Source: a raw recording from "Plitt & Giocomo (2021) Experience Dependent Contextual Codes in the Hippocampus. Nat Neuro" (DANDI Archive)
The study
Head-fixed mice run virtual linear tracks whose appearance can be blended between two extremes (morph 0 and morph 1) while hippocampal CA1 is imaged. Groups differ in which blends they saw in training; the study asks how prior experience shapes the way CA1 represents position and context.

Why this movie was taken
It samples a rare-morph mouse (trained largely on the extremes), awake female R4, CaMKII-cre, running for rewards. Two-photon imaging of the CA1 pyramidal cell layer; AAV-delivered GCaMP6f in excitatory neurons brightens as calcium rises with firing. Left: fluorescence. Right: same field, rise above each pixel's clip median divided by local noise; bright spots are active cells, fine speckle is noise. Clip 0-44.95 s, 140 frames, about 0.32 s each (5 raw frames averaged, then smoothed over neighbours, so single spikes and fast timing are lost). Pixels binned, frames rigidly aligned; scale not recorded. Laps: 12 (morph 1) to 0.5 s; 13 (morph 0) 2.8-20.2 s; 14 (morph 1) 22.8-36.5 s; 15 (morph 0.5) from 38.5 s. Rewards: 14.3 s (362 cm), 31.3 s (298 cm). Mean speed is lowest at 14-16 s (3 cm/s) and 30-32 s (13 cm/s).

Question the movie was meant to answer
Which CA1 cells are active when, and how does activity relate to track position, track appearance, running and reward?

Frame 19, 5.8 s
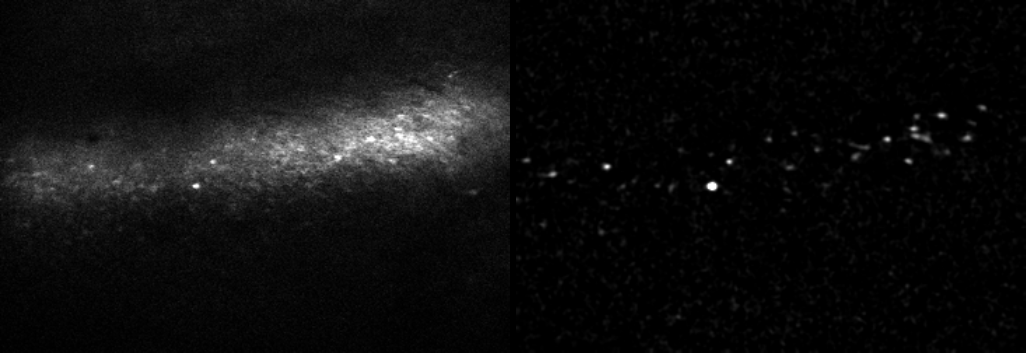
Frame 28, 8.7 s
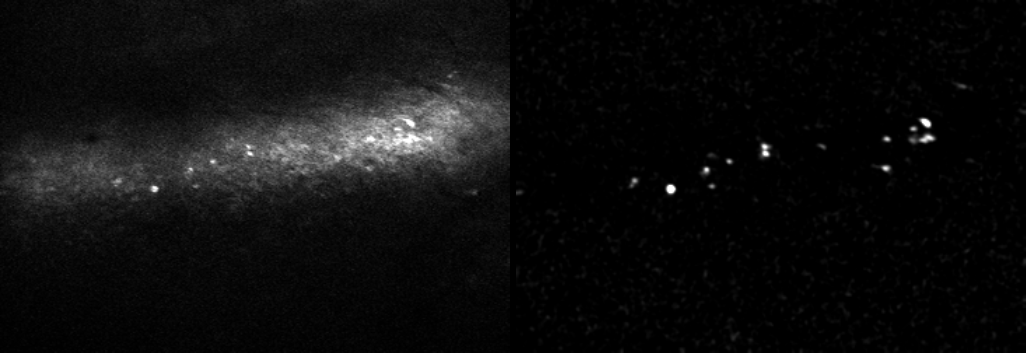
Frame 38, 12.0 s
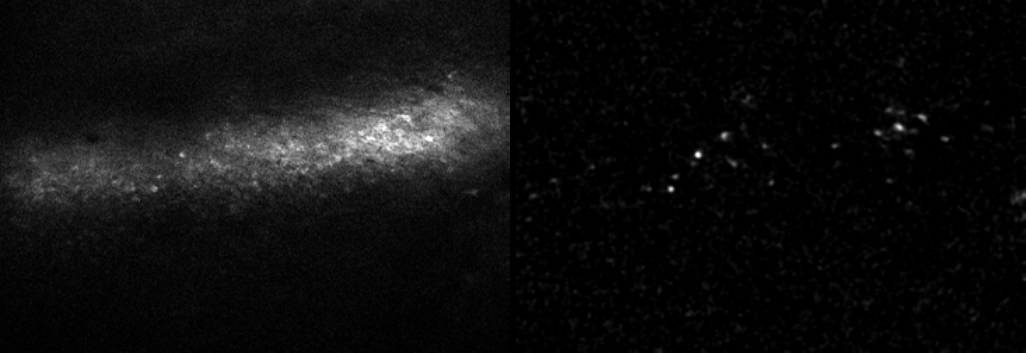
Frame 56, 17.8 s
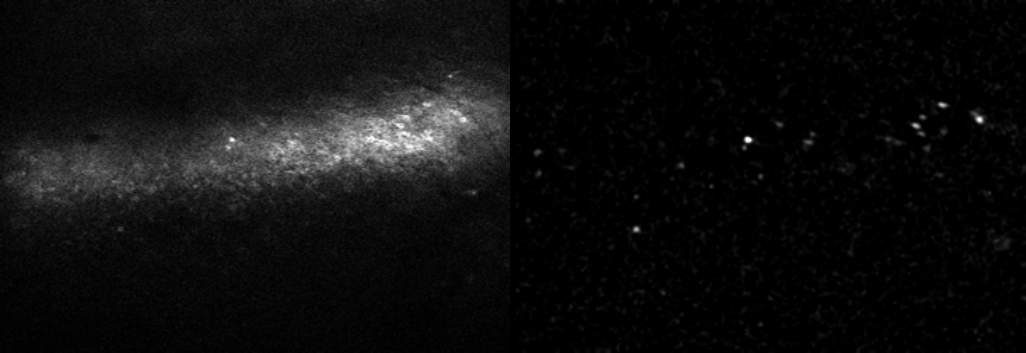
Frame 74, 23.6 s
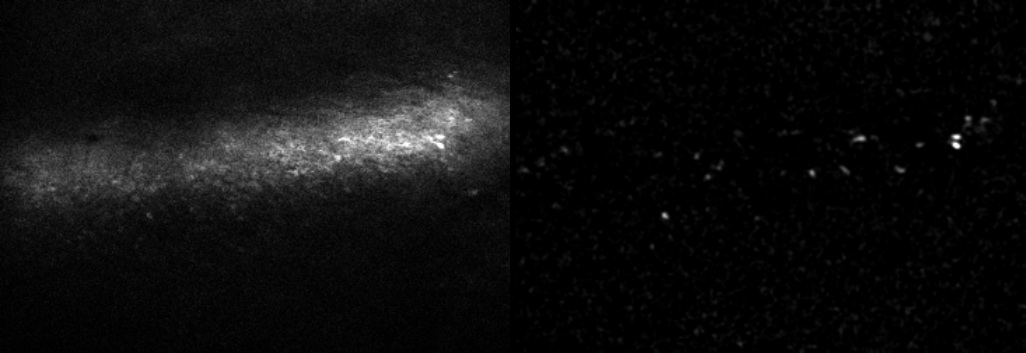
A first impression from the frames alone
A multi-cell gap sequence recurs after both morph 1 laps, at nearly the same delay from lap end. Seen: many active spots at 1.0 s coincide with spots at 37.2 s, including weak ones: the mid-layer leader, a neighbour toward the sparse end, one just below the leader, and at least two fainter dense-end cells. The 2.3 s set recurs at 38.2 s in the same way: dense-end leader, mid-layer leader (by then fading beside a touching neighbour), a soma outside the band, a weak lower dense-end cell and a faint spot above the layer. Lap 12 ends at 0.5 s and lap 14 at 36.5 s, so the delays are about 0.5 against 0.7 s and 1.8 against 1.7 s. At 20.4-21.7 s, after the morph 0 lap, most of these cells are weak or absent. Inference: the match goes beyond two or three leaders, and gap activity behaves like a timed sequence chosen by the preceding context, perhaps a trace of the finished lap. Gap 3 is not a pure copy. It adds the touching mid-layer neighbour and a soma that was also active in gap 2. Running speed, screen content or chance with only three gaps remain possible.

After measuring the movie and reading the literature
Between-lap activity echoes the track just finished
In one recording, ten hippocampal cells lit up strongly, in similar order, in both pauses after laps on one virtual track while only two did so in common with the pause after the other track, probably because activity from the end of the lap runs on into the pause; whether this is memory or something still on the screen is untested.

What cannot be settled comes first. The record does not say what the mouse saw between laps, the source paper could not be opened, and the clip holds three pauses. The strictest test of the main movie did not establish that newly active cells distinguish the preceding track.

The observation itself is sound. After two morph 1 laps many of the same CA1 cells flashed in similar order. Across 132 spots, pauses 1 and 3 match frame by frame at r=0.63, against 0.15 and 0.07 for pairs involving the pause after the morph 0 lap, and none of 2,000 shuffles reached this. Ten strongly active cells are shared by pauses 1 and 3, two by each other pair. Dropping the fifteen best shared cells leaves 0.31. Motion and focus are equal throughout. Some named cells, notably the soma outside the band, were also active in the other pause.

The meaning is narrower than a private sequence of the pause. The match begins before the lap ends, so end-of-track activity runs on. As cells active at lap end and the first 0.65 s are removed, the early contrast falls from 0.62 to 0.18 (-0.05 to 0.45). Averaging and smoothing spread lap-end activity into the pause, although they cannot link pauses 36 s apart. The excerpt contains only half a second of lap 12.

The past fits better than the future. Pauses 2 and 3 precede laps sharing a map, yet are unlike early; pauses 1 and 3 precede different maps and match. A second session of the same mouse is the clearest test: all three pairs of pauses after laps ending alike match, and all three pairs with the pause after an unlike lap are lower, under the strict test too (contrast 0.37, 0.22-0.53). Mouse R2 agrees marginally (0.13, 0.01-0.26), with one cross pair as high. F2 leans the same way, F5 fails by label, and R5 repeats nothing. Over 22 pairs, four of five with similar lap ends have similar early pauses, against five of 17 without. An apparent merging of pauses toward the next start held only in the second session, where the coming map was shared, so I do not claim it.

I conclude, at about 60%, that activity tied to the map used at lap end continues into the pause, alongside a component common to all pauses. Memory, remaining scenery and slow calcium are not separated. Retrospective splitter cells and odor-specific delay sequences are known. The nearest study, of two virtual tracks with a dark teleport, found track ends that stayed similar between tracks. Only the setting is new here. Aligning every pause of full sessions, with the display known, would decide it.

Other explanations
1. Screen content: track-specific scenery or a curtain seen early in the gap. Untested. For: specificity strongest near lap end; stripe begins on the track. Against: later work from this laboratory used a gray tunnel after a black curtain (PMC12229899), but the 2021 display was not verified. About 20% as sole cause.
2. Calcium decay plus smoothing of lap-end activity. For: contrast shrinks from 0.62 to 0.18 as lap-end cells and the first 0.65 s are removed. Against: cells peaking 0.4-2.4 s into the gap; strict contrast 0.37 in rec_15970530. About 12% as sole cause; certainly a contributor.
3. Generic gap sequence. For: out-of-band soma and others active in all three gaps; quiet-cell r 0.20-0.25 with gap 2; 0.43-0.47 for unlike gaps in rec_15970530. Present as an added component; does not explain the contrast.
4. Upcoming context. Against in both R4 sessions. For in one R2 pair: gaps 2 and 3, both before morph 0.5, early 0.17, late 0.19 in quiet cells.
5. Running speed or licking. Against: listed speed in gap 1 (27-38 cm/s) is nearer gap 2 (29-40) than gap 3 (44-53); no lick bout falls in a gap. Not fully matched; about 3%.
6. Motion, focus, chance. Against: checks. About 1% for cell matching; but with three gaps, association with preceding context alone has a one in three chance of picking this pair.
7. Elapsed time versus distance: undecided.

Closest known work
PMC11964937 (Sun et al. 2025; opened, passages): nearest. CA1 imaging, two virtual tracks, 2-s dark teleport. Same: gap activity joins one lap to the next. Differs: beginning and end of the two tracks stayed correlated across trial types in most mice; here lap-end and early-gap activity differ after different maps. Those tracks share nearly all cues; these do not.
PMC12229899 (Sosa, Plitt, Giocomo 2025; opened, passages): same laboratory; reward-relative sequences extend sparsely into the teleport and track-relative cells crowd the track ends. Differs: the passages read compare no gaps by preceding context.
PMC9829411 (Duvelle et al. 2023 review; opened, passages): retrospective splitter cells. Same principle, mostly mazes.
PMC12588557 (Dorian et al. 2025; opened, passages): odor-specific CA1 sequences tile a delay; trained memory task.
PMC7229120 (not opened; search abstract only): trajectory splitters by calcium imaging.
Left as new: only the setting, an untrained between-lap gap grouped by the map of the finished lap.

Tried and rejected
Convergence across the gap as a general claim: held in 3 of 3 unlike pairs of one session only; dropped.
Strict quiet-cell contrast in the main movie: interval includes zero, while the same test finds a contrast in rec_15970530 (0.22-0.53).
New-rise vectors: did not separate main-movie pairs, though they find matches in rec_15970530 (0.65-0.71).
Looser quiet-cell late contrast: interval includes zero at thresholds 2.5 and 3.
Nominal morph as general selector: F5 gaps 1 and 3, both after 0.75, early r=-0.18, gaps after 1 and 0.75 0.36.
R5 and F2 as decisive tests: laps barely repeat.
Time versus distance: inconclusive.
z>8 counts among quiet cells: no shared 1-3 cell; too few cells (4, 5, 9).
The earlier Spearman 0.94 between lap-end and early-gap similarity falls to 0.78 under the strict test.
One search was refused, none left.

